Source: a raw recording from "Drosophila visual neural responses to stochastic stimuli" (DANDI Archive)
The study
The authors image neurons of the motion-detection circuit in the optic lobe of living fruit flies viewing visual stimuli. They alter single cell types to ask how the timing of excitatory and inhibitory inputs sets the speed tuning of the direction-selective T4 (light-edge) and T5 (dark-edge) cells.

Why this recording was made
It is one of many across genotypes, not chosen for what it shows. In this female, tetanus toxin blocks synaptic output of the amacrine cell CT1, an inhibitory input to T4. T4 and T5 carry GCaMP6f (brighter when calcium rises), imaged by two-photon at 930 nm. Left: fluorescence, fixed contrast. Right: dF/F against each pixel's 25th percentile in the clip, -52% (black) to +270.6% (white), dim pixels damped. The clip is the first 780 of 12762 raw frames, 4 averaged per frame, 0 to 59.69 s, about 0.31 s apart (assuming 13 Hz; the series header says 3 Hz). Scale and stimulus times are not stored. Frames appear already motion-corrected: black margins and jumps can be artefacts, as can bright edges in the right panel; stripes or uniform flicker are probably stray stimulus light. Orientation may be rotated or mirrored.

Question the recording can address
Does calcium in T4 and T5 change during this minute with CT1 output blocked, and if so where and when?

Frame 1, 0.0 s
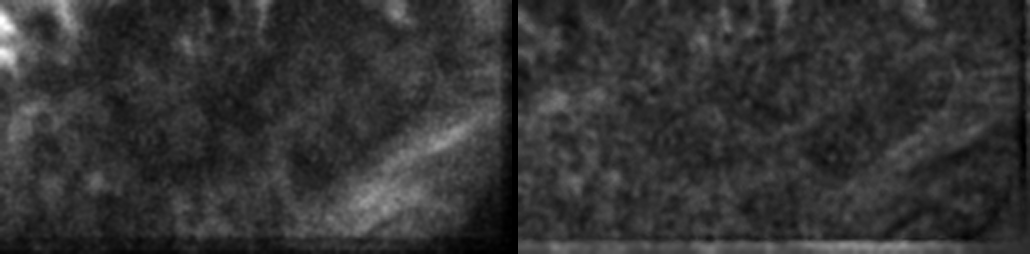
T4 and T5 cells are where the fly visual system first computes the direction of motion: T4 for moving light edges, T5 for dark ones. T4 dendrites lie in the innermost medulla layer and T5 dendrites in the first lobula layer, and both send axons to the lobula plate, where four layers each receive cells tuned to one direction. In other work, T4 combines fast excitation from Mi1 and Tm3 with offset inhibition from Mi4, C3 and CT1, plus Mi9, so the relative timing of these inputs sets which direction and speed drive it best. CT1 is a single wide-field GABAergic cell per optic lobe that acts column by column (PMC7069908). It is also the inhibitory partner of the four excitatory Tm inputs on T5 dendrites (PMC12548851). Tetanus toxin stops its vesicle release here, so T4 should lose one of several inhibitory arms and T5 probably its main one.

GCaMP6f outlines an oblique band of labelled processes, probably a neuropil layer, and brighter clumps at the opposite corner, perhaps terminals or cell bodies; without a scale or orientation, I cannot assign them. The cells appear close to their resting calcium: dF/F is low and grainy, with only faint patches slightly raised among the processes far from the band. The band's raw brightness therefore mostly reflects dense labelling or resting calcium, not a response. The bright bottom strip is a registration edge.

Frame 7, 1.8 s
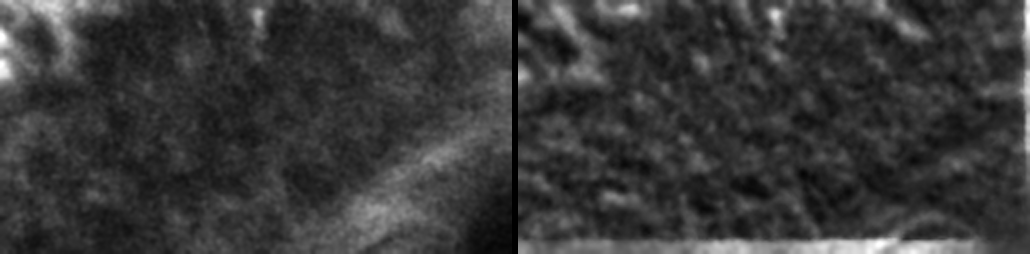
T4 and T5 show no coordinated calcium response here. The best candidate is a small patch of processes on the side away from the oblique band: it stands above its surroundings from about 0.3 to 1.2 s, in raw fluorescence as well as dF/F, then is lost by 1.5 s. A rise lasting about a second would fit GCaMP6f reporting a brief depolarization of a few neighbouring processes, with calcium entering and then being cleared. However, the fine texture of the whole field is different during that second, other small patches brighten and dim alongside this one, and all revert together when the tissue shifts. The brain has therefore more likely moved in depth, so that a different set of neurites lies in focus.

The dF/F rise among the clumped processes by 1.8 s is probably movement too, because it follows their outlines as paired light and dark streaks. The oblique band gains slightly at 0.3 to 0.6 s and settles again, without a sustained response. Losing CT1 inhibition therefore has not left these cells visibly firing in widespread bursts, although without a control or stimulus times, a subtler effect cannot be judged.

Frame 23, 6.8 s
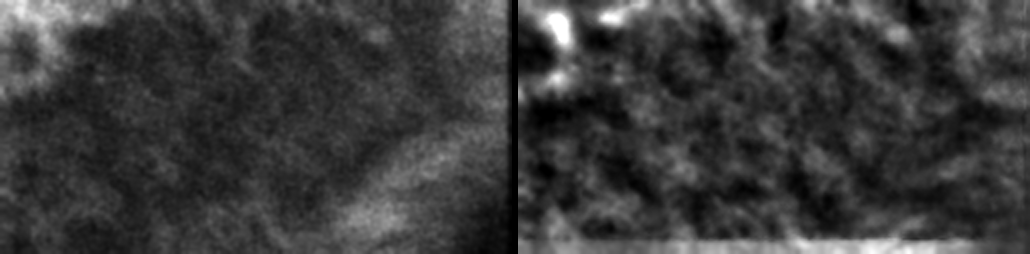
T4 and T5 again show no calcium rise that can be separated from movement of the brain in this living fly. The strongest candidate is in the clumped processes opposite the oblique band: two spots stand out in dF/F by 2.8 s, persist to 5.2 s, nearly vanish at 5.8 s and return at 6.8 s. A real response would probably brighten the clump itself, but its raw fluorescence keeps a similar brightness while its ring-like outline shifts around a dark centre, and dark patches flank the spots. The ring could be a cell body with GCaMP6f excluded from the nucleus, or processes around an unlabelled gap.

At 5.8 s dF/F flattens across the whole field as the registration margin changes, probably because the tissue is back near its usual position. The band changes shape by 6.8 s without clearly brightening, which suggests a tilt or focal shift. A small local response could be hidden under this movement, so the effect of silencing CT1 remains unresolved.

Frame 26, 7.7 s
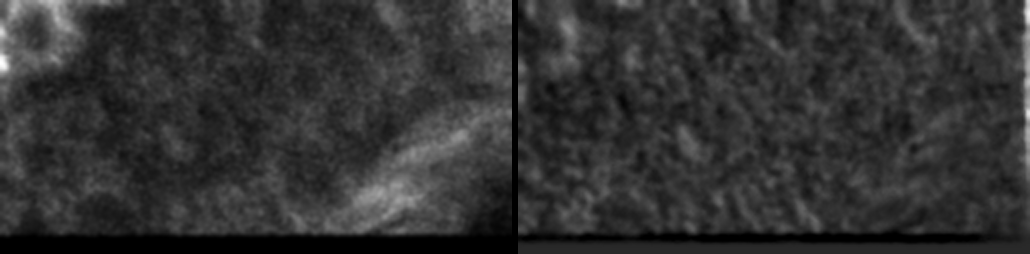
T4 and T5 show no clear calcium event as the brain settles back toward its usual position, and the strongest candidate from the last note is now weaker. The two dF/F spots in the clumped processes fade from 7.1 to 7.7 s, but the ring-like labelled structure there becomes sharper and brighter in raw fluorescence. If calcium were being cleared, GCaMP6f would dim instead. The dark patches beside the spots vanish with them, so the whole pattern was probably displacement or defocus of densely labelled membrane.

The oblique band also resolves into finer parallel strands by 7.7 s with little dF/F change, which fits neurites returning to focus rather than firing. A compact spot among the sparse central processes still stands slightly above its neighbours, but similar texture was there at 6.8 s, so I would not call it a response. With CT1 output blocked, these cells still show no sustained, widespread calcium rise.

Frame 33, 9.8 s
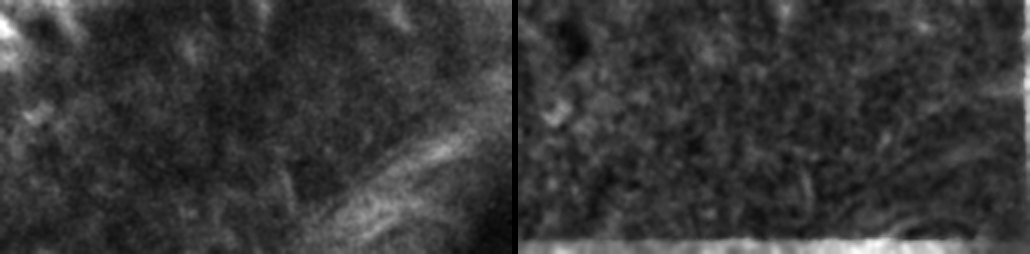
T4 and T5 probably stay near their usual calcium level here, with movement again producing the larger changes. From 8.3 to 8.6 s the tissue sits close to its common position and GCaMP6f dF/F is nearly flat across band, clumps and sparse processes, so this is the cleanest view so far of cells without a phasic response. It cannot exclude a steady calcium increase caused by losing CT1 inhibition, because the baseline comes from the same clip.

By 9.2 s the brain has shifted: the ring-like structure opens and leaves a dark dF/F patch, which is more likely displaced membrane than falling calcium. A compact spot near the clumps appears in both raw fluorescence and dF/F and lasts through 9.8 s. It could be an active varicosity, but it lies where the patch of 0.3 to 1.2 s stood, and the surrounding fine texture has also returned to what it was then. The brain has therefore probably revisited the same depth and brought the same process into focus. The thin strand beside the band, clear at 9.8 s, probably has the same explanation.

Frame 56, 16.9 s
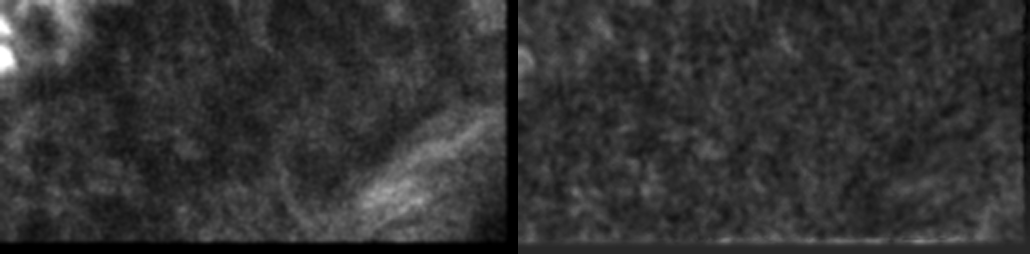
A small group of T4 or T5 processes probably has a brief calcium rise here, the best candidate so far. An elongated patch among the sparse processes, between the clumps and the oblique band, brightens in both raw GCaMP6f fluorescence and dF/F at 14.2 s, is strongest at 14.5 s and has nearly gone by 14.8 s. The ring-like structure and band keep nearly the same form, and the patch has no paired dark streak, so lateral displacement explains it poorly. A small shift at the margin still leaves a process briefly entering focus possible.

If real, this would be calcium entering one or a few neighbouring neurites and clearing within about 0.6 s, as GCaMP6f can follow. A local signal would suit cells that each view a small part of the visual field, but its trigger is unknown.

The same place is also raised, more weakly, at 12.6 to 12.9 s, within a faint diffuse rise of the sparse processes that fades by 13.5 s. Weak shared activity could do this, but stray light and the tissue shift at 12.9 s could as well. Elsewhere dF/F stays nearly flat, so blocking CT1 output produces no widespread burst. The compact spot from 9.8 s is lost by 11.1 s as the tissue shifts back, which favours focus over activity.

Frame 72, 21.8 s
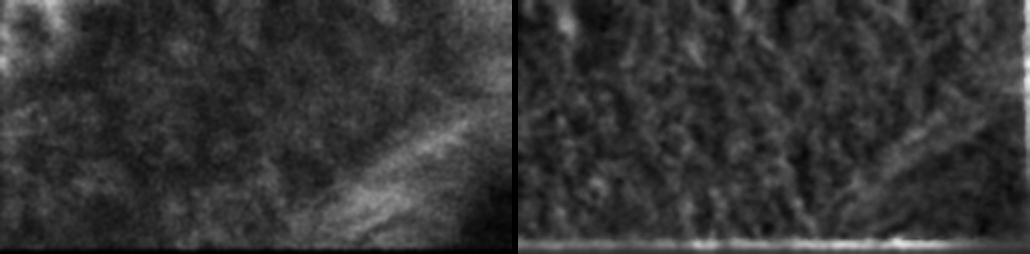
T4 and T5 stay close to their usual calcium level until about 19.4 s, then brain movement takes over again. Between 17.8 and 19.4 s GCaMP6f dF/F is almost flat across the sparse processes and band, while the ring-like structure and the strand beside the band hold their form. The local rise suspected at 14.5 s does not recur in this quiet stretch, so it remains a single, unconfirmed candidate.

From 20.9 s dF/F rises along the band's edge facing the sparse processes, and by 21.8 s it is stronger. Calcium entry into a row of neighbouring neurites could produce this, but the band's raw fluorescence does not clearly brighten. At 21.8 s the ring blurs, dims and shifts toward the corner, and light and dark texture appears across the whole field. The labelled processes have therefore probably moved sideways and partly out of focus. With CT1 output blocked, there is still no convincing widespread response.

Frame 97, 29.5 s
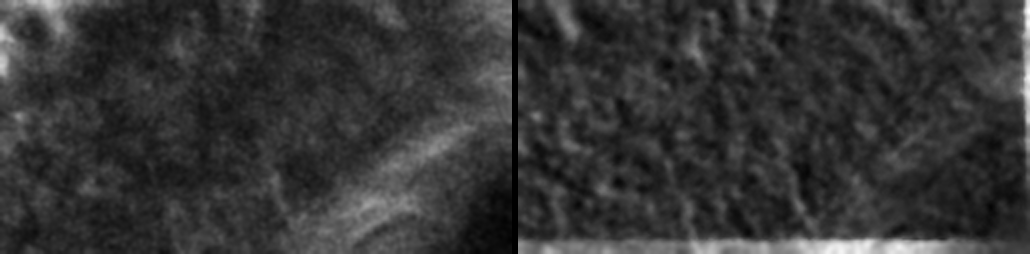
T4 and T5 stay near their usual calcium level for about five seconds, until the brain is displaced again. The rise along the band's edge at 21.8 s is almost gone by 23.1 s, as the ring-like structure returns, which supports movement over calcium entry. From 24.3 to 28.3 s GCaMP6f dF/F is nearly flat across band and sparse processes, with no repeat of the 14.5 s candidate. The cells show no bursting here despite blocked CT1 output, though a steady offset would be invisible.

At 29.5 s the ring shifts back toward its corner, and thin strands stand out near the band, much as at 21.8 s. The brain has probably returned to a similar displaced position, perhaps through body or muscle movement, bringing other neurites into focus. A diffuse patch beyond the band's upper end also brightens, but it abuts the registration edge and the raw signal there resembles 21.8 s, so labelled tissue entering view is likelier than local activity.

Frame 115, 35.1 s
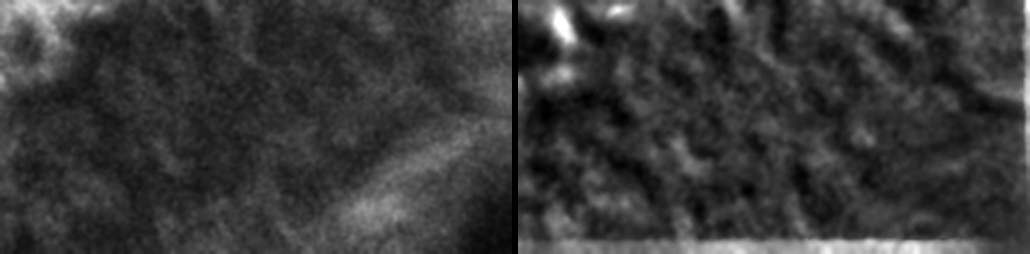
A small group of T4 or T5 processes very probably takes up calcium at 31.7 s, before the brain drifts away from its usual position again. The brain has just returned from the displaced position of 29.5 to 31.1 s, and at 31.4 s the site is dark. At 31.7 s a compact patch with a short side branch, among the sparse processes far from the clumps, brightens strongly in both raw GCaMP6f fluorescence and dF/F. It is about half as strong at 32.0 s and gone by 32.3 s. No dark patch accompanies it, and the ring-like structure keeps its form and place, so displacement explains it poorly; a shift in depth is possible but would need to spare its surroundings. A rise within about 0.3 s and a graded fall suit calcium entering one terminal or a few neighbouring neurites and being cleared.

From 33.2 s two spots in the clumped processes strengthen steadily to 35.1 s. A slow calcium build-up could do this, but the ring-like structure slides the same way at the same time, its labelled wall covering what had been its dark centre and reaching previously dim tissue. Dark patches flank both spots, much as at 2.8 to 6.8 s, so the same movement has probably recurred. CT1 output is blocked, yet brief local activity remains; nothing widespread appears.

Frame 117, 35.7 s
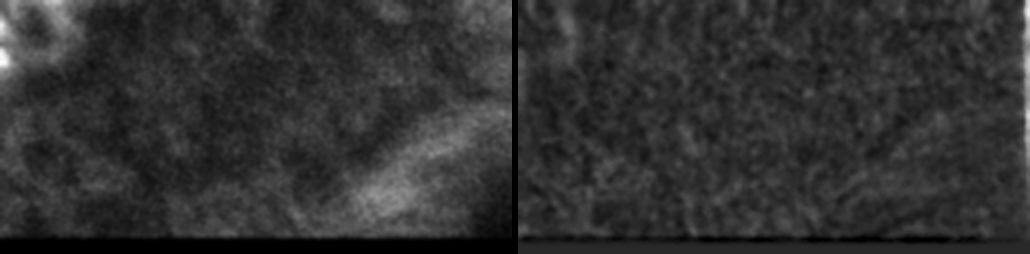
T4 and T5 are back at their usual calcium level, and the two spots that built up over about two seconds in the clumped processes are almost gone within 0.6 s. GCaMP6f might dim nearly this fast after calcium is cleared, but clearance would not also fill in the dark patches beside the spots. Both fade together while the ring-like structure moves back toward the field's edge, supporting the earlier reading of displaced labelled membrane. The slow drift and quick return would suit a body or muscle movement that relaxes, though its source is not visible.

By 35.7 s, very bright labelled tissue stands beside the ring in raw fluorescence with little dF/F there, so it is probably dense labelling returning to its usual place rather than active cells. The band regains a sharper edge, also with little dF/F. With CT1 output blocked, no lasting or widespread calcium rise remains once the brain settles.

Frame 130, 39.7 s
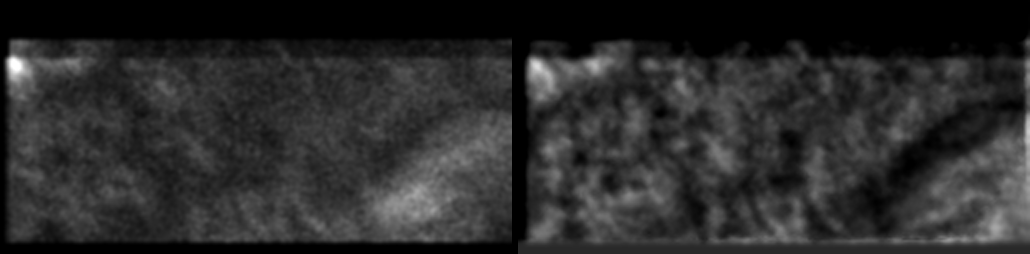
T4 and T5 stay near their usual calcium level for more than three seconds, then the brain lurches in what is probably the largest movement so far. From 36.3 to 39.1 s, GCaMP6f dF/F is nearly flat across band and sparse processes while the ring-like structure keeps its form. A compact spot among the sparse processes stands slightly above its neighbours for much of this time. It could be a small local calcium rise, but a slow drift at the margin makes a process entering focus as likely.

At 39.4 s a short bright streak appears near the clumps in both raw fluorescence and dF/F, with weaker patches beside it. It is absent at 39.1 s. It could be a calcium rise in a few processes just as the brain begins to move, but a stepped margin shows that the averaged frames were already misaligned, so displaced bright membrane is as likely.

By 39.7 s, most of the ring has left the view and the band has lost its fine strands. The band's edge facing the sparse processes goes dark in dF/F while tissue beyond it brightens, as expected when dense labelling slides sideways and defocuses; calcium changes would not readily make this pair. The effect of blocking CT1 output cannot be read from this moment.

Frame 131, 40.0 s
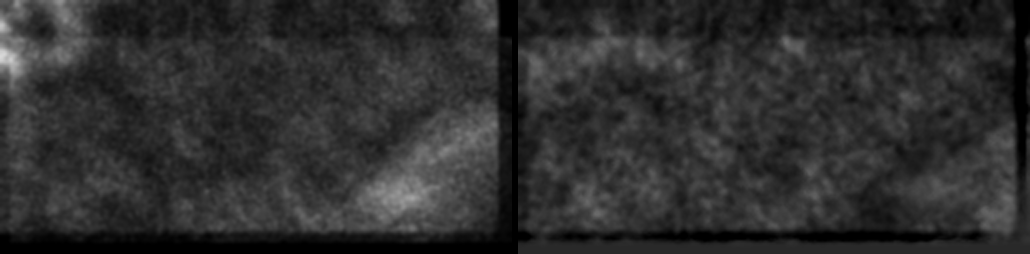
T4 and T5 show no calcium response as the brain springs most of the way back within about 0.3 s, which supports reading the 39.7 s pattern as displacement. The dark dF/F edge of the band and the brighter tissue beyond it fade together, while the ring-like structure re-enters view with its dark centre enclosed. GCaMP6f dimming after calcium clearance could explain the loss of the bright side, but not the simultaneous filling of the dark side or the ring's return. The ring is bright in raw fluorescence yet barely raised in dF/F, as expected of dense labelling near its usual place.

The return is probably incomplete: the band remains smooth, without its fine strands, and a weak dF/F rise persists on its far side, next to the registration margin. Residual defocus is likelier there than lingering calcium. So rapid a recoil suggests a brief muscle or body movement, though its source is unseen, and it says nothing about the loss of CT1 output.

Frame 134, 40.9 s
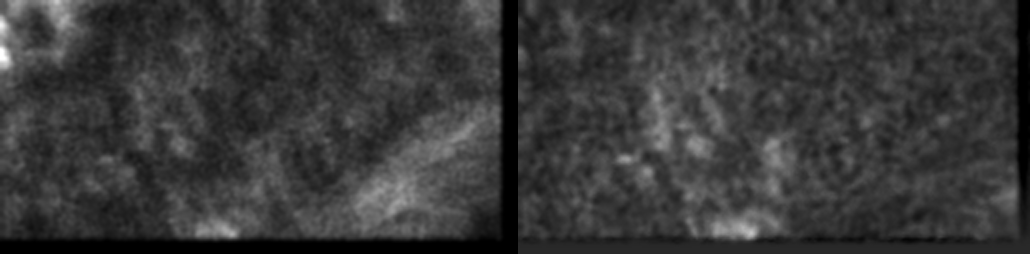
A wide group of T4 or T5 processes probably takes up calcium together here, the broadest candidate so far, although each patch is weaker than the one at 31.7 s. The brain settles first: by 40.3 s GCaMP6f dF/F is nearly flat and the band's fine strands return. Between 40.6 and 40.9 s, several separate patches among the sparse processes brighten in both raw fluorescence and dF/F, including elongated strands, a compact spot and a strong patch at the registration edge.

The ring-like structure and band keep their places, and nothing dims to pair with the patches, so sideways displacement fits poorly. A faint rise spreads over the whole field as well, so stray light may add a little. The margin does shift slightly, so the edge patch is less secure and a change of focus remains possible.

If real, the rise within about 0.3 s suits near-simultaneous depolarization of several neurites, perhaps by shared visual input, though no stimulus time confirms this. The band stays comparatively quiet, so the activity is regional. Without a control, it cannot be attributed to losing CT1 output.

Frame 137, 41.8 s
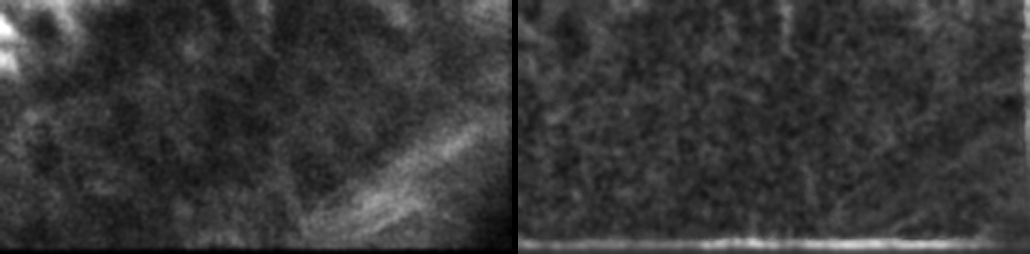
T4 and T5 return close to their usual calcium level, without settling whether the 40.9 s rise was activity or a change of focus. Most of the separate patches among the sparse processes, including the strong one at the registration edge, are lost by 41.2 s in both raw fluorescence and dF/F, while a weak, diffuse rise remains and fades through 41.5 s. A compact spot lingers faintly to 41.5 s, and it is lost by 41.8 s. The graded part of this decline fits GCaMP6f dimming after a very brief calcium rise, although losing whole patches in about 0.3 s is fast.

In that same step the band splits into different strands, somewhat more than it usually changes between frames, although the margin hardly moves and the ring-like structure stays in place. The imaged plane has therefore probably shifted a little in depth, so I would rank neurites passing through focus and shared depolarization about equal.

A thin strand near the top edge appears by 41.5 s and persists, probably another neurite entering focus. With CT1 output blocked, no sustained activity follows.

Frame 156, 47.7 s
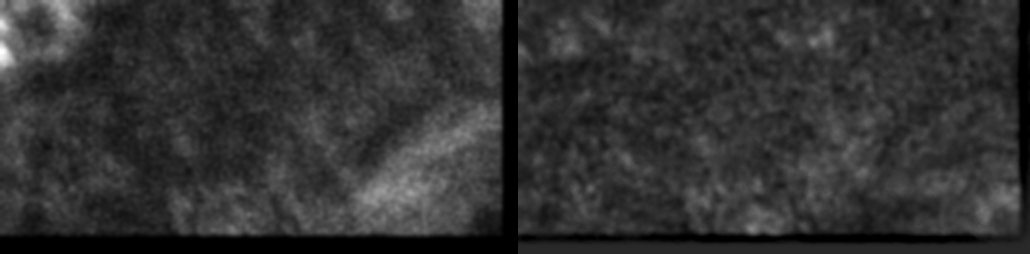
T4 or T5 processes very probably take up calcium locally at 46.8 s, at least as convincingly as at 31.7 s and over a larger patch. The brain is first displaced, giving paired light and dark texture at 43.7 s, then settles: at 45.8 s GCaMP6f dF/F is nearly flat. A beaded, elongated cluster beside the lower end of the band begins to brighten at 46.5 s and peaks at 46.8 s in both raw fluorescence and dF/F, along with a compact spot and fainter patches nearer the clumps. It is about half as strong at 47.1 s and lost by 47.4 s. From 46.5 to 47.1 s the band and ring-like structure keep their place and form and nothing dims beside the cluster, so neither sideways movement nor a change of focus explains it well.

The beads could be neighbouring varicosities or fine branches depolarized together, perhaps by visual input, though no stimulus time confirms it. The graded rise and fall within about a second fits calcium entering and then being cleared. By 47.7 s only weak, diffuse patches are present. The activity is local and brief, and without a control it cannot be attributed to losing CT1 output.

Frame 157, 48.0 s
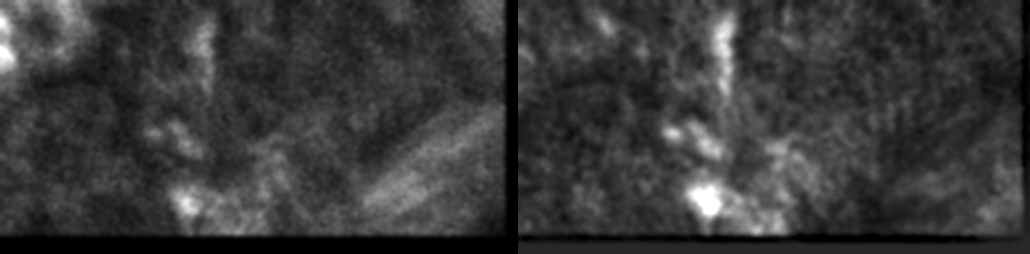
A group of T4 or T5 processes very probably takes up calcium together here, now the strongest and widest rise in the clip. Within about 0.3 s, a long thin strand, a beaded pair and a compact patch near the lower registration edge brighten among the sparse processes, in both raw GCaMP6f fluorescence and dF/F; the patch nears the top of the dF/F scale. Weaker tissue between them and the band also rises. The compact patch is where the 31.7 s rise stood, so the same terminal or cluster has probably been active again, this time with neighbours.

The ring-like structure stays almost in place, and the band's strands change no more than they usually do between frames. Only faint dark dF/F borders the band, as a slight shift of the margin would give, so displacement or a focal change cannot easily explain so large a rise.

The fast, shared onset suits several neurites depolarized by common input, perhaps a visual edge, while the band stays quiet. Losing CT1 output cannot yet be credited.

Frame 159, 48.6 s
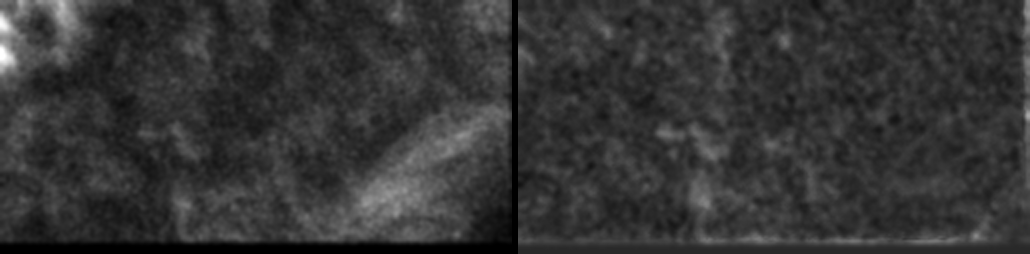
The T4 or T5 processes that brightened at 48.0 s return close to their usual calcium level within about 0.6 s. The long strand, beaded pair and compact patch fade in step, dimmer at 48.3 s and only faint traces at 48.6 s, in both raw GCaMP6f fluorescence and dF/F. The compact patch keeps roughly two thirds of its rise at 48.3 s and a fifth at 48.6 s, and the same set of processes stays outlined throughout. This graded, in-place decline fits calcium being pumped out and sequestered after a brief shared depolarization, at a speed GCaMP6f could plausibly follow.

The margin shifts a little and the band softens from fine strands into a broader sheet over the same interval, so some movement contributes. However, the band changes no more than it often does between frames, and the ring-like structure stays put, so neurites simply leaving focus is the weaker explanation. A calcium event is very probable but brief; blocked CT1 output leaves no prolonged activity here.

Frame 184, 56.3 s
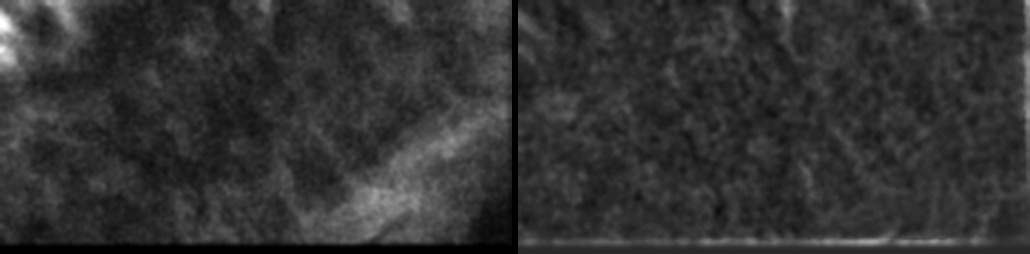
A group of T4 or T5 processes very probably takes up calcium at 49.8 s, narrower and weaker than at 48.0 s but with the clearest shape. Among the sparse processes, varicosity-like beads form an open ring, with a fainter tail running toward the lower end of the band. They brighten strongly in both raw GCaMP6f fluorescence and dF/F, with no matching dark patches. Only a faint trace precedes them at 49.5 s; they are dimmer but keep their layout at 50.2 s, and little is left by 50.5 s, so the event lasts less than about a second.

The clumped ring keeps its place, and the beads fade without moving, so sideways displacement explains this poorly. The band's strands do rearrange more than usual around this time, so a depth change may contribute. The beads could belong to one terminal arbor or a few neighbouring cells depolarized together, close to the processes active at 48.0 s but not the same ones.

From 52.3 to 56.3 s the processes are quiet. Thin strands near the top edge and band at 56.3 s probably reflect drift, as the band's strands rearrange. Blocking CT1 output has not abolished brief local activity, but its effect remains unmeasured.

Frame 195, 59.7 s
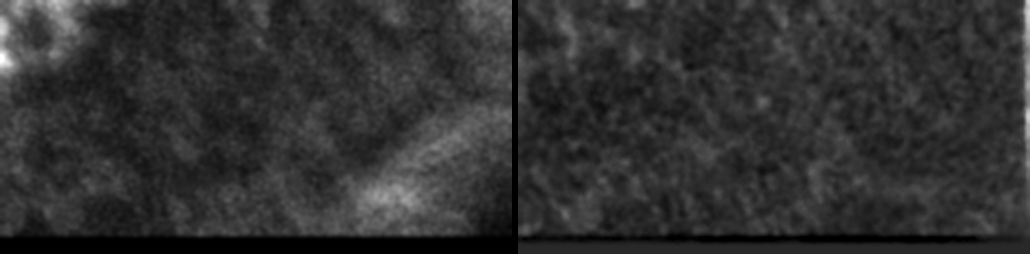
T4 and T5 end the minute close to their usual calcium level, with only gradual brain drift and no new event to set beside those at 46.8 to 49.8 s. GCaMP6f dF/F stays low and grainy among the sparse processes through 59.7 s. A thin strand near the top edge is clear at 56.3 s, weak at 56.9 s, present with varying strength from 57.5 to 58.8 s and lost by 59.1 s. Repeated calcium entry into one neurite could do this, but the registration margins also shift, so a process moving in and out of focus is likelier. The band loses its fine strands and its lower end becomes a compact bright patch in raw fluorescence with little dF/F, while a weak rise on its far side fades by 59.1 s, which also fits drift.

Over the whole clip, the believable activity is brief and local, at 31.7, 46.8, 48.0 and 49.8 s, all among the sparse processes. With CT1 output blocked, the cells show no sustained or widespread rise above their own baseline; whether CT1 loss changed their responses needs controls and stimulus times.

